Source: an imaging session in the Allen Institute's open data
# A motor cortex neuron that seemed to learn while the brain slid out of focus

For a quarter of an hour, one neuron in a mouse's motor cortex appeared to do what it was being paid to do. Its fluorescence drove a water spout toward the mouth. It grew 35% brighter, the spout's journey took about half as long, and the task was twice made harder. Then the tissue returned to its original focal plane, and much of the improvement vanished within seconds.

The neuron gave no sign of having learned. It was slightly dimmer during trials than between them, and its steady glow plus measurement noise was enough to earn the water. Yet the surrounding cortex followed the task. One cell built up toward the first lick, another rose afterwards, and a pair swelled together in the pauses. This session shows a motor cortex following a reward that it was probably not controlling. It also measures how closely the physical movement of a brain can imitate learning and inhibition.

## The circuit and the task

Layer 2/3 of motor cortex combines sensory input with signals about planned and ongoing movement, and feeds the deeper layers that send commands out of the cortex. A brain-computer interface tests how flexible this circuit is. One cell, the conditioned neuron, is made the sole cause of reward, and the brain must discover how to drive it.

Other work shows that it can. In an earlier version of this task, the conditioned neuron's response grew on average 2.2-fold within 40 trials while most of its neighbours changed little. It fired in brief bursts, which delivered most of the spout's movement in the last second before reward (Daie and colleagues, bioRxiv preprint, 2026).

Here, two-photon imaging followed 29 hand-picked cells, 120 µm deep in primary motor cortex, near the top of layer 2/3. The mouse was a six-month-old female, four days into water restriction and so probably early in training. The records name neither the indicator nor the labelled cell type. I take the signal to be calcium, uncorrected for the glow of surrounding fibres. Three minutes of rest were recorded before the 25-minute task.

Between trials the spout stayed at the mouth. It began a 7 mm withdrawal 0.75 seconds before the tone that started each trial. Whenever the conditioned neuron's brightness exceeded a threshold, the spout advanced in proportion to the excess. If it arrived within 10 seconds, a lick released water. After a success and a three-second pause, the next trial waited until the neuron had stayed near or below threshold for 0.2 seconds.

The spout arrived on 92 of 98 completed trials, and the mouse collected 91 rewards. She licked as it came close, first touching it a median of 0.6 seconds before arrival. All the measurements below come from this one session.

## 1. The conditioned neuron earned water without bursting

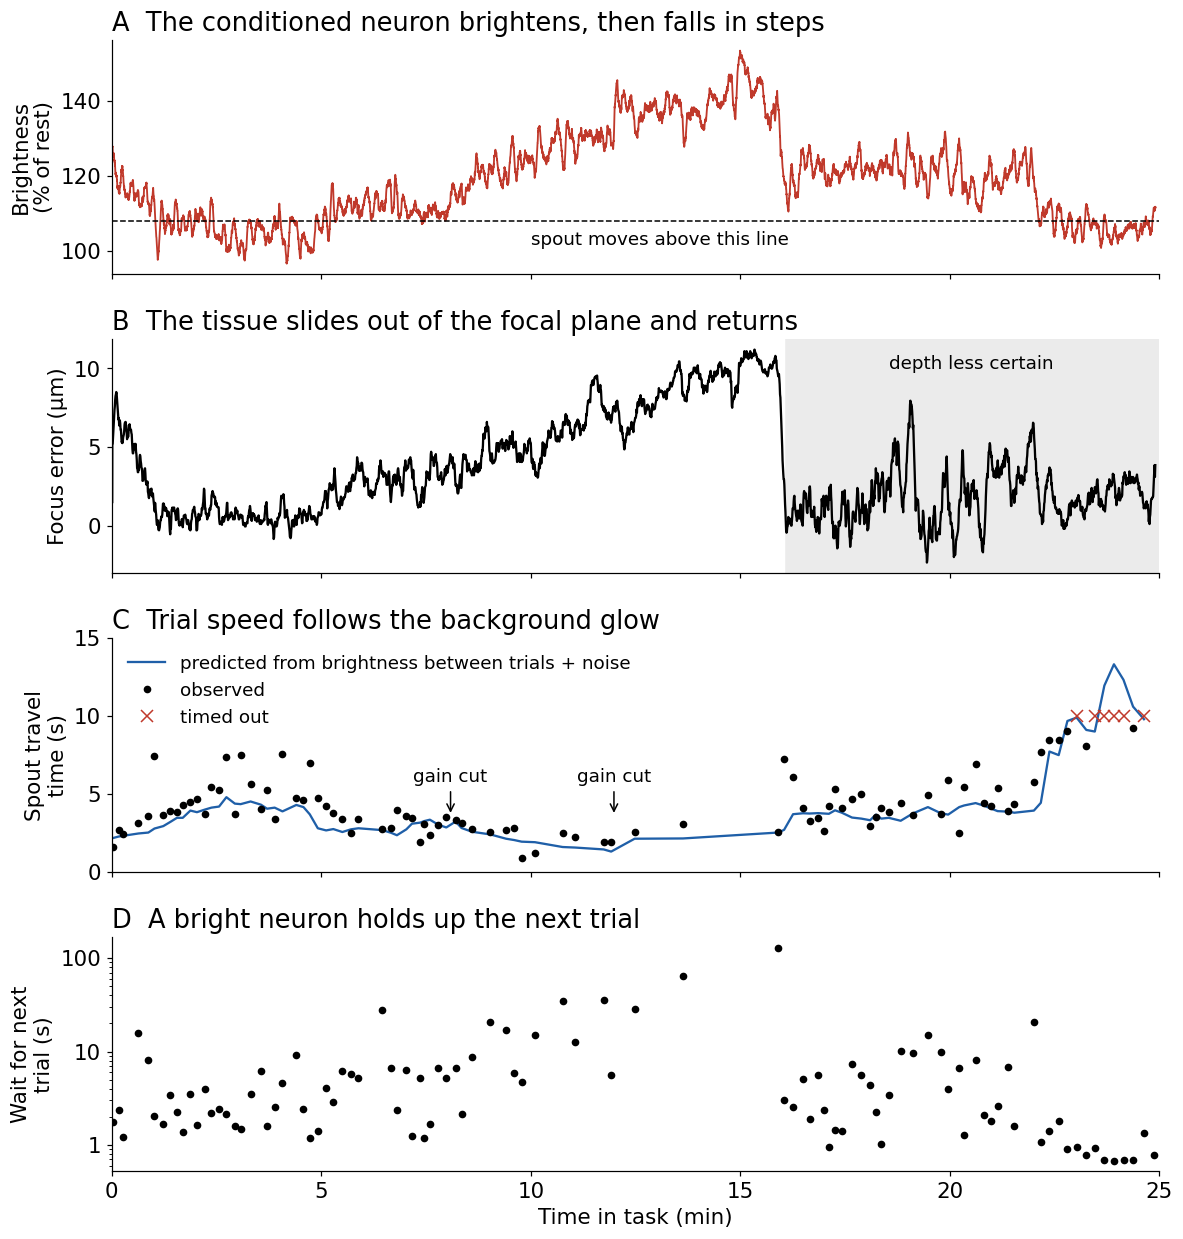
The conditioned neuron (panel A) produced just one marginal sharp flash in 25 minutes. Over stretches of a minute or two, about 94% of its variance was flicker that was independent from one image to the next. That is the signature of counting too few photons, since calcium changes far more slowly.

The flicker mattered because the threshold lay only 8% above the cell's resting brightness, while single images scattered by about 18%. A third of the images taken at rest already crossed it. Upward flickers pushed the spout forward, and downward flickers never pulled it back. The interface worked as a ratchet. Played through the task's opening settings, the resting signal would have delivered the spout in time on 96% of attempts, typically in 7.6 seconds.

A stand-in neuron, made only of the real cell's brightness between trials plus random noise, would have succeeded on about 93 of the 98 trials. The real one succeeded on 92. The stand-in also predicted which trials would be fast and which slow (correlation 0.75; panel C). Real trials took 17% longer than predicted, because the real neuron was 3% dimmer during trials than between them, partly through licking. It was dimmer on 80 of the 98.

Nor did a final burst develop. The spout crept in, covering only a fifth of its path in the last second. During that second, as licking began, the neuron sat 5.0% below its running baseline on the first 20 rewarded trials analysed, and 3.5% below on the last 20. Isolated spikes could have hidden in the noise, but the task did not need them.

## 2. A 9 µm slide imitated learning and then starved the task

Between the third and fifteenth minutes, the tissue drifted about 9 µm in depth relative to the focal plane (panel B). That is most of the width of a cell body. The conditioned neuron's 35% brightening followed the drift closely (correlation 0.94 over the first 16 minutes). The opening minute ran the other way. The tissue began about 7 µm out of focus, the neuron was bright, and the first three journeys each took under three seconds. As the focus recovered, the neuron dimmed and the trials slowed.

During the drift, the spout's median travel time fell from 4.7 seconds on trials 6 to 27 to 2.5 seconds on trials 43 to 54. The gain, the spout speed bought by a given brightness, was cut to 79% and then to 47% of its starting value. Even so, the trials stayed fast.

At 16 minutes the focus returned within about ten seconds, probably because the experimenter corrected it. The conditioned neuron lost 15% of its brightness, and journeys lengthened from 2.6 seconds to a median of 4.2 over the next six minutes. The other cells changed at the same moment, by anything from a 23% loss to a 17% gain. Those that had brightened most during the drift lost most at the return (correlation −0.83 across the 29 cells).

The probable mechanism is geometric. A thin optical section cuts each cell at a different height, so one displacement brings some cells further into the section and takes others out. The result can look as selective as plasticity.

With the focus restored, the conditioned neuron remained 13% brighter than it had been early on. But the typical cell was 11% brighter too, so this remainder did not single out the rewarded neuron. It could be a general rise in activity or a change in the optics.

Brightness also carried a cost. A neuron that is always above threshold cannot give the moment of quiet that starts the next trial. The wait grew from a median of 2.2 seconds to 29, 64 and finally 130 seconds (panel D). Rewards fell from 5.4 per minute to fewer than one, just when the neuron looked most successful.

At 22 minutes the neuron dropped another 10%, and the other cells repeated the pattern of the earlier refocusing (correlation 0.78). All six timeouts came after this step, and the mouse had almost stopped licking by the end. She may have been sated, but the dimmer neuron and the reduced gain are enough to explain the timeouts.

## 3. Licking moved the cortex, and the movement looked like inhibition

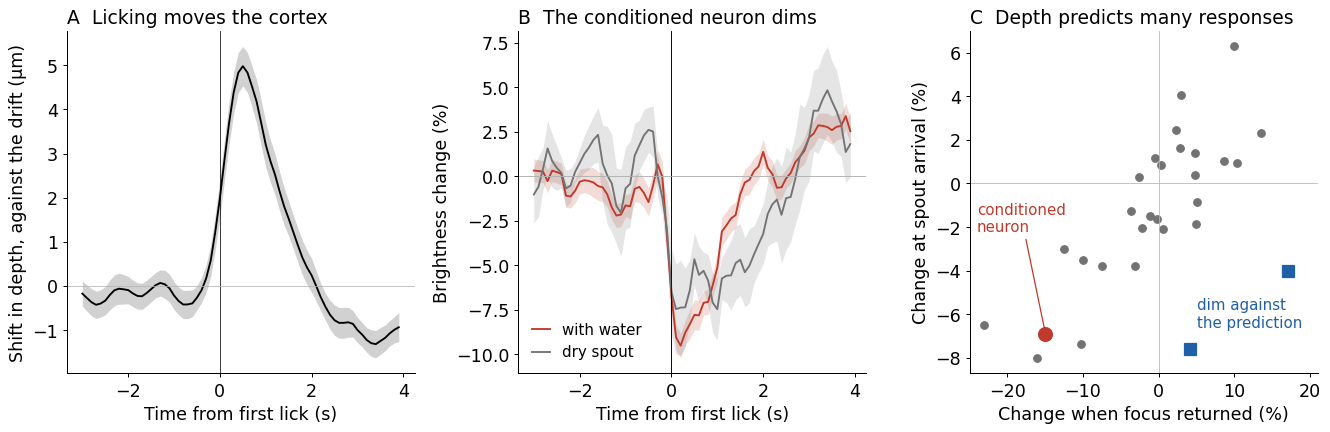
Taken at face value, the population was richly tuned. Twenty-five of the 29 cells changed in some phase of the trial by more than chance. At the spout's arrival, 13 cells dimmed and four brightened. The conditioned neuron dimmed by 6% on average, and did so on 78 of the 88 rewarded trials analysed.

But the cortex moved at that moment. During the first 16 minutes, the microscope's motion tracker showed licking displacing it by about 5 µm in depth, opposite to the slow drift. The shift peaked half a second after the tongue first touched the spout and was over by two seconds (panel A; shading shows standard errors). The conditioned neuron dimmed in step with it (panel B). Jaw and tongue movements probably transmit force to the skull and brain. Movement in depth is a known source of false signals in behaving mice (Ryan and colleagues, Journal of Physiology, 2020).

The refocusing provides an independent test, because it showed how each cell responds to a change of depth. That sensitivity predicted the cells' responses at spout arrival (correlation 0.63; panel C). For the conditioned neuron it predicted a dip of nearly 6% on these early trials, against an observed 7%. After allowing for tissue movement and for changes shared across the field, only six of the 17 arrival responses remained, and the conditioned neuron's dip shrank to a third or less. Some real lick-related inhibition remains possible.

Water was not required. In six sustained bouts between trials the mouse licked a dry spout, and the cells showed almost the same pattern as in rewarded bouts (correlation 0.91). What looks like a reward response at arrival is therefore mostly a consequence of licking.

Licking also pushed the tissue sideways, which the tracker partly confused with depth, so the 5 µm is approximate. From 16 to 22 minutes the tracker hopped between two sideways positions, and the apparent depth shift reversed while the cells kept their arrival responses (correlation 0.88). Each hop moved the cells' measuring outlines about 4 µm and instantly changed their brightness by up to 10%. Once the tracker settled, all eight remaining bouts shifted the tissue in the original direction.

## 4. Two cells swelled together in the pauses

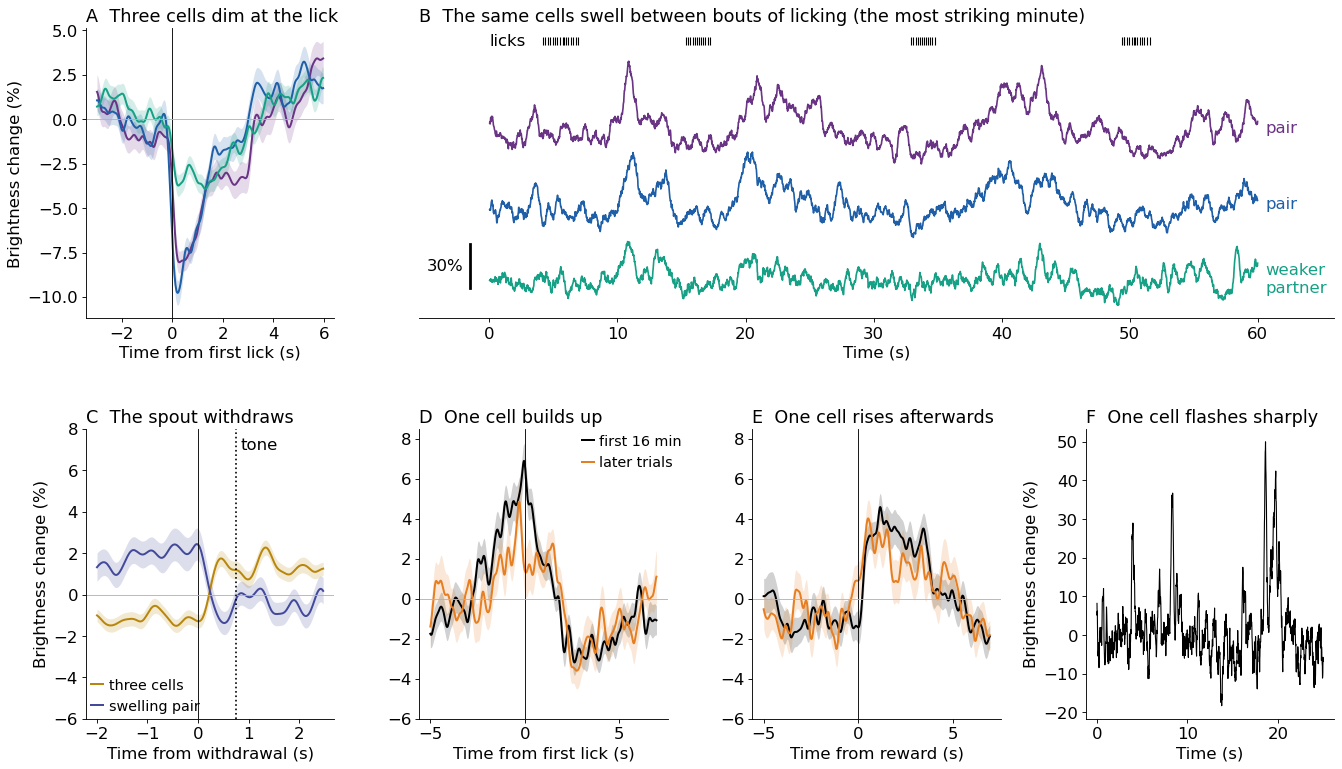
The best candidates for real suppression were three cells that dimmed at the start of licking and took about three seconds to recover (panel A). A pair fell by 8 to 9% and a third cell by 3.5%. Depth could not explain two of these dips, since one of the pair was barely sensitive to it and the third cell should have brightened. Both of the pair were sensitive to sideways movement, however, and only about half of each dip remained after allowance for movement.

Between bouts, the pair rose in shared swells lasting several seconds, the largest reaching about 40 to 50% above baseline (panel B). Away from trials and licking, they had a correlation of 0.52, the highest of all 406 pairs. The typical pair had 0.06, and the third cell followed only loosely (0.2 to 0.3). Allowing for movement and field-wide changes left the pair at 0.39, where chance rarely exceeded 0.12. Their image-to-image noise was unrelated, so they were not one cell measured twice. Other cells just as sensitive to sideways movement rose only 1 to 2% during the swells.

During the rest period before the task, the same pair was barely coupled (0.10), and their largest swells came late in the session. Their partnership may depend on the animal's state, although three minutes of rest is a short sample.

A plausible mechanism is a common input that is active during waiting and is withdrawn, or overridden by inhibition, when the mouse acts. There is precedent in whisker motor cortex, where about half of layer 2/3 neurons reduce their firing as whisking starts (Sreenivasan and colleagues, Neuron, 2016). The swells are stronger evidence of neural activity than the abrupt dips.

## 5. A few cells marked the withdrawal, the approach and the aftermath

The circuit's sequence began before the tone. About half a second after the spout started to withdraw, three cells had risen by 2.5% and the swelling pair had fallen by 3% (panel C). The tissue barely moved, and the changes held on trials with no recent licking. The mouse may have felt or heard the spout leave.

While the spout was approaching and before licking began, the tissue's average displacement in depth was only about 0.3 µm. In this period three cells brightened by 1.6 to 2.7%, and four dimmed by 0.7 to 1.7%. The rises and the largest dip survived the allowance for movement, and across the population the changes bore no relation to depth sensitivity (correlation 0.06).

The clearest cell, one of those that rose at the withdrawal, climbed for about two seconds before the first lick (panel D). It averaged 4.2% above baseline in the final second and was above baseline then on 70 of 88 trials. After drinking it fell about 3% below baseline. The whole refocusing had changed this cell by only 3%, so the slight change of depth cannot account for its ramp. It may reflect preparation to lick, or the sensation of the approaching spout. The images did become less like their reference during the approach, which hints at fidgeting or vibration. Allowing for that roughly halved the cell's response but did not remove it.

Another cell, also nearly insensitive to depth, did the reverse (panel E). It was slightly dim during the approach, rose within half a second of reward and stayed raised for about four seconds, averaging 2.8% above baseline. Its response was 6.2% on the 19 trials that followed waits longer than eight seconds, and 1.9% on the others, which hints at surprise or arousal. However, the long waits clustered in mid-session, and the cell also rose briefly in five of the six dry bouts, so it is not a pure water detector. Both cells repeated their patterns before and after the refocusing.

Motor cortex is known to carry cue and reward signals even in simple conditioning, where reward does not depend on any learned movement (Lee and colleagues, eLife, 2022). These cells fit that picture: a moving spout, a tone and a drink are enough to give the circuit a sequence. The signals are small, however. Changes in blood vessels can produce behaviour-locked signals even in neurons carrying a fluorescent protein that does not sense activity (Yogesh and colleagues, eLife, 2025), and that cannot be excluded here.

## 6. Only one cell flashed repeatedly

A burst of spikes usually gives a sharp calcium flash in a single cell. Only one of the 29 did this repeatedly (panel F). It produced ten flashes of 19 to 52%, typically fading within about half a second, while the other cells moved by only 0.5% on average. Six of the ten fell within one 44-second episode. No other cell had more than two such events, and none had any during rest. The flashing cell had no matching downward events, so these were unlikely to be noise.

Fast, private signals could therefore be seen, though only when they exceeded about 20 to 30%. Their scarcity elsewhere may mean that the cells fired sparsely or that the indicator responded weakly. It could also mean that many cells fired steadily, as inhibitory interneurons often do, giving a standing glow with slow modulations. That last possibility would suit the swelling pair, but it is a guess.

## 7. A slow darkness crossed a third of the cells

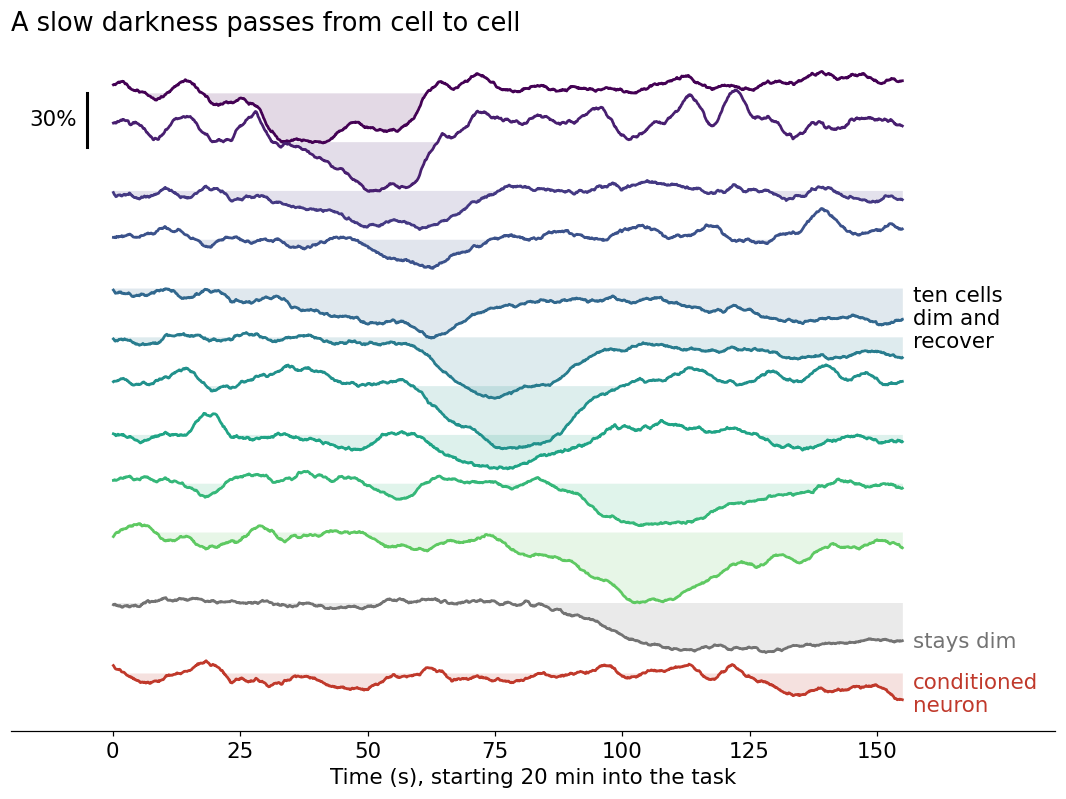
About 20 minutes into the task, ten cells each dimmed by 16 to 39% and then largely recovered. Each stayed below half its dip for 15 to 35 seconds. Their darkest moments were staggered over 62 seconds (the figure lists them in that order). An eleventh cell lost about a quarter of its brightness and stayed dim. The conditioned neuron was largely spared, and the mouse collected seven rewards while the event passed.

These dimmings were probably not inhibition. They were smooth, they ran across several trials, and they reached cells that otherwise barely fluctuated. A shift of the whole field would have struck the cells at the same time. A spreading depolarisation, the slow wave that can silence cortex, would have begun with a large calcium surge, and there was none.

My guess is a small obstruction moving through the light path, such as a bubble or debris in the fluid above the window. A local vascular change is also possible. The cells' positions were not available, so the path cannot be traced.

## What this circuit was doing

This patch of cortex contained a few cells that distinguished waiting, approach and the aftermath of a lick. Their average task responses were a few percent, no larger than the effect of moving the tissue by half a cell's width. No pupil, eye or body measurements were available, so the share owed to arousal is unknown.

The conditioned neuron showed no learned activation, and the task gave it little reason to. Water came on nearly every trial without any burst, at a pace set largely by focus and photon noise. The session therefore leaves open whether this neuron could have learned. It does show that a 94% success rate, faster trials and a brightening target cell can all occur with no detectable neural control.

